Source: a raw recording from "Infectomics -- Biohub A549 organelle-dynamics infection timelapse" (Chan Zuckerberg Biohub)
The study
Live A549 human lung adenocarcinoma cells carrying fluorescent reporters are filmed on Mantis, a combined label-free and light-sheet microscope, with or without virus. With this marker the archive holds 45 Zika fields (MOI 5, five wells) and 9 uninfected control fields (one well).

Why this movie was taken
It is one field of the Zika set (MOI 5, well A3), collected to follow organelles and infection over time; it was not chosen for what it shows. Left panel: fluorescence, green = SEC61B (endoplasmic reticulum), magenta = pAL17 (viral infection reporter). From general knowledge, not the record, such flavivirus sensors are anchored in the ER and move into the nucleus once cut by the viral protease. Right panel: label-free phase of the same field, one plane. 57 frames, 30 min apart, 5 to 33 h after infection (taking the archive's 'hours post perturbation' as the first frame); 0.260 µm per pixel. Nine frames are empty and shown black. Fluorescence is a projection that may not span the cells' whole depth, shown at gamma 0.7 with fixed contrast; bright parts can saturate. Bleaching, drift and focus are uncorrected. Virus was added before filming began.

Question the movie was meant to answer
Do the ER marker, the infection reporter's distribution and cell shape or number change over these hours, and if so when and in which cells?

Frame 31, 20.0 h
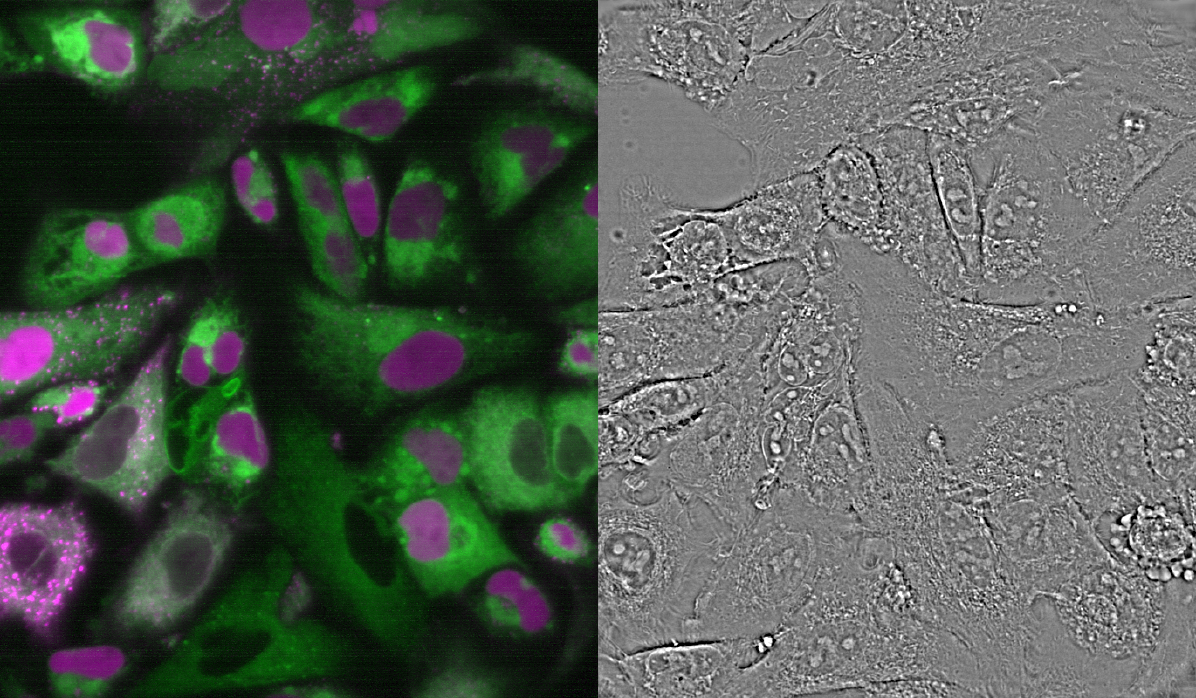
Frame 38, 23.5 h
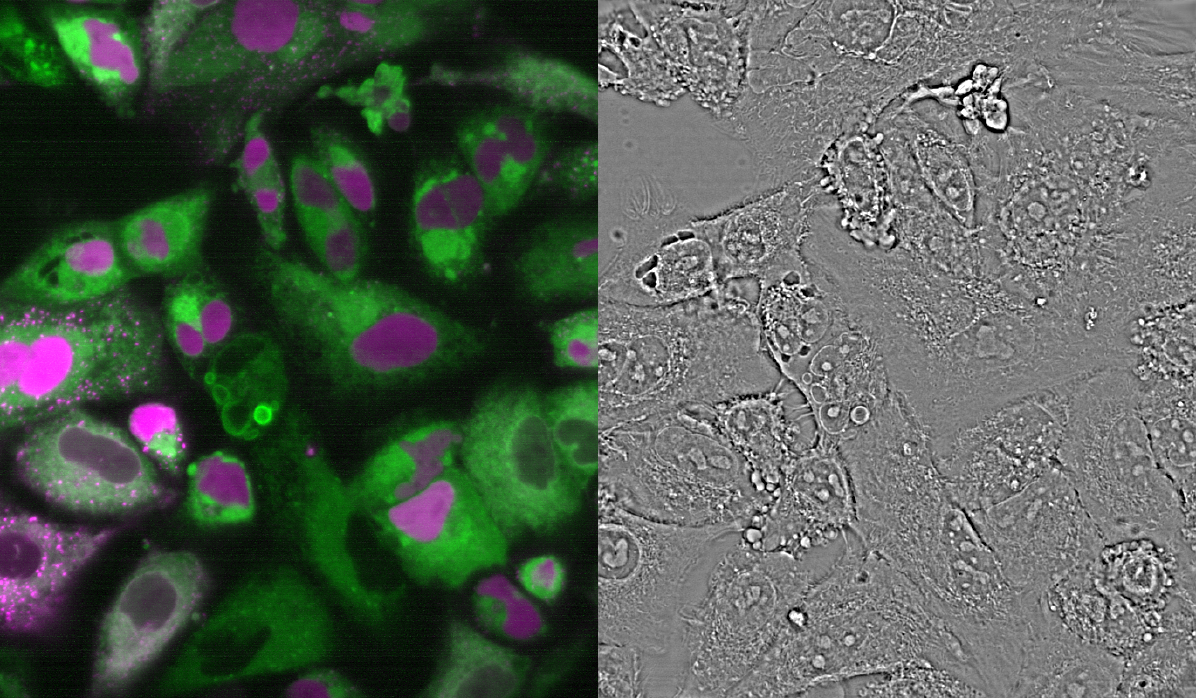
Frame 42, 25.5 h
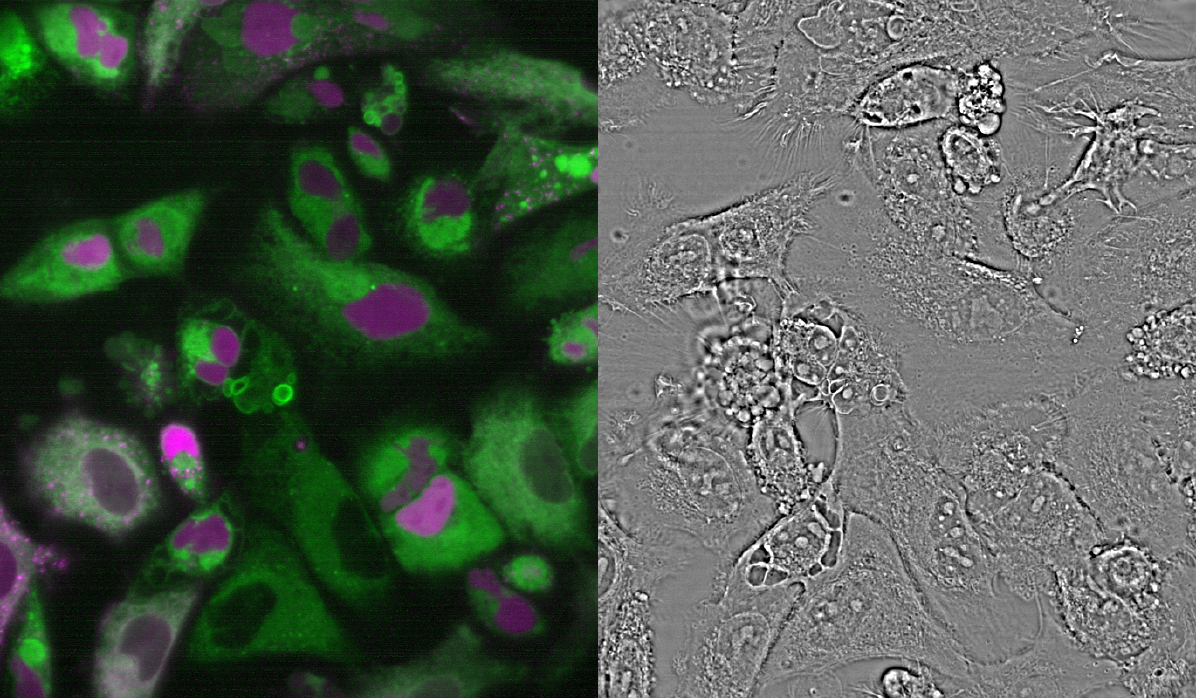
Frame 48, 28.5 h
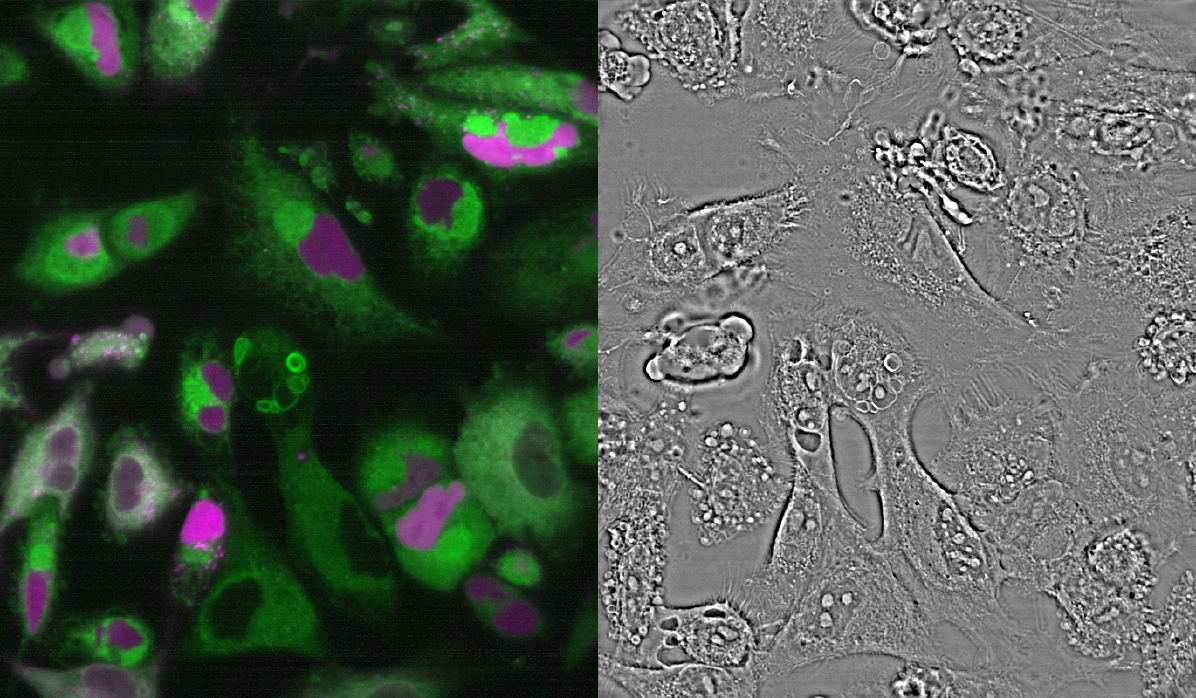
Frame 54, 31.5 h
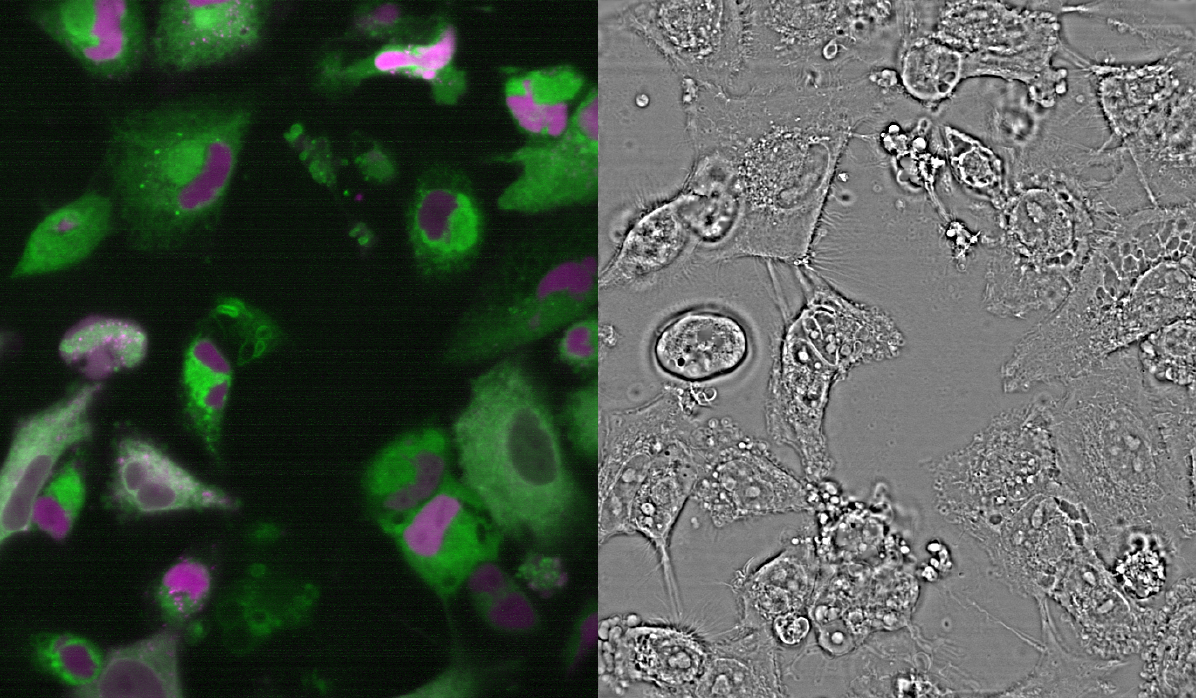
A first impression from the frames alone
ER-bordered vacuoles appear to resolve in two reporter-switched cells, which live on for hours. In the left cell of the pair, SEC61B parts around clear spaces at the outer end from about 20 to 24 h. By 25 to 26.5 h the ER there looks continuous again, and the cell lives until about 31.5 h. In the bilobed cell, SEC61B loops surround clear spaces from about 25 to 29 h. They are gone or much reduced by 30.5 h, while the ER mass and nuclear reporter stay. Zika-induced vacuolation is usually described as a route to death. Two apparent recoveries suggest a transient, perhaps osmotic or ER-volume, response that infected cells can reverse. This goes beyond the notes, which say only that one cell survived its vacuoles.

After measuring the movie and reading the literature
Vacuoles in Zika-infected cells can shrink away
In Zika-infected cultures, four of ten bubble-filled lung cancer cells that were followed by eye lost their large clear bubbles and stayed intact for at least one and a half to seven hours, though at least two of the four later died.

First, the limits. The tests that would settle this (z-stacks, compartment markers, finer intervals) are not available here, and a matched count against controls was tried twice and failed. What follows is a small visual series with one measured cell.

Zika-infected cells are known to fill with vacuoles, usually described as a step towards paraptosis-like death. Here some such vacuoles go away while the cell stays intact. In the left cell of the upper-left pair, small phase-dark vacuoles appear at 19 h, become fewer and larger by about 22 h, shrink at 24.5 h and are gone by 25-25.5 h. SEC61B shows the spaces opening and filling in: hole area goes from 53 px to 678 px (about 46 µm²), then to 127 px at 25 h and 20 px at 26.5 h. It rises again to 282 px at 28 h, which I attribute, untested, to the seam with the neighbour. The cell blebs at 32 h. The bilobed cell loses nearly all its vacuoles by 30.5-31 h and is intact at 33 h; its measured area does not confirm this. The brightest rings beside it belong to a reporter-dark neighbour that dies.

Of 10 vacuolated cells followed in four infected movies, 4 cleared and stayed intact for at least 1.5 h: these two and two reporter-positive cells in B2. One A4 cell cleared within one interval, but its spaces may be border gaps and its reporter was not checked. One large cell in this movie cleared most of its spaces and died about 1.5 h later. Three kept them and one is unclear. Cells were picked because vacuoles were visible, so 4 of 10 is not a rate. Sampled control frames show no comparable clusters, but the controls overlap in one well.

Could the projection or single plane have produced this? Partly possible: vacuoles could leave the depth shown. Stable focus of debris, gradual shrinkage and agreement of two channels in cell 1 make it unlikely, not excluded. Frames are 30 min apart, so short events are missed.

Seen: loss of vacuoles. Untested: virus causation, osmotic or ER-volume mechanism, compartment. Recovery is too strong: cell 1 and one B2 cell died after clearing.

The record has no paper. Transient virus-linked vacuolization is an established category, and Zika-linked vacuoles are known. Their reversal in Zika-infected cells was not found in a limited search, and the primary report was not reached.

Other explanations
1. Vacuoles leave the imaged plane or projected depth (about 15%). For: one phase plane, projection of unknown span, cells change shape. Against: nuclei and fixed debris stay in focus; gradual shrinkage over frames 36-40; SEC61B fills the space.
2. Spaces are gaps or pockets between cells (about 10% for the main cases; higher for the space between the pair at frames 25-26 and for A4 frame 30). Against for cell 1: septated spaces inside SEC61B-filled cytoplasm at frames 31-38.
3. Not virus-specific (light, crowding, dying neighbours). This is about cause, so it can hold together with true shrinkage. For: controls are one well without vehicle, and automated counts did not separate them from infected fields. Against: no large clusters in the control frames viewed; dark granules in one control cell persist and enlarge.
4. Vacuolation still precedes death, only later. For: cell 1 dies at 32 h, the B2 lower-left cell is shrunken by 27.5 h and dead by 29.5 h, the binucleate cell dies about 1.5 h after clearance. Against: cell 2 is alive at the end, but with only 2-2.5 h of follow-up. Not excluded.

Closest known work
Nearest opened: PMC9555206 (passages): Zika-infected human neural progenitors form vacuoles, more at 72 h, reduced by heparin; it cites massive vacuolization and paraptosis-like death in Zika-infected HeLa cells, fibroblasts and astrocytes. Same: Zika-linked vacuoles. Differs: other cells, described as a step to death, no reversal in the passages read.
PMC5342458 (opened, passages): review separating transient, osmotic vacuolization from irreversible, death-linked vacuolization; SV40 shows both. Same: transient vacuoles under a virus are a known category. Differs: no Zika in the passages returned.
PMC11581322 (not opened, search result): BK polyomavirus, transient vacuolization of renal cells from 3 h at very large doses; different virus, early wave.
PMC7508361 (not opened): Zika in human myoblasts, caspase-independent effect.
The primary Zika vacuolization report was not reached (title search; an id tried from memory was not in the open collection).
Left as new, within this limited search: live, single-cell loss of vacuoles in reporter-positive Zika-infected A549 cells.

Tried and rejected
Two automated vacuole counters over six movies failed: galleries showed mostly cell borders, nuclei and texture. Their totals do not separate infected from control: a check, infected 269, 210, 267, 161 and controls 259, 223; a check, infected 208, 171, 180, 130 and controls 209, 154. They therefore do not support an infected/control difference; that contrast is visual, from sampled frames. The per-cell SEC61B-hole measure followed cell 1 to clearance but not cell 2; the phase-dark measure followed neither. Reading the bright rings as cell 2's own was rejected.

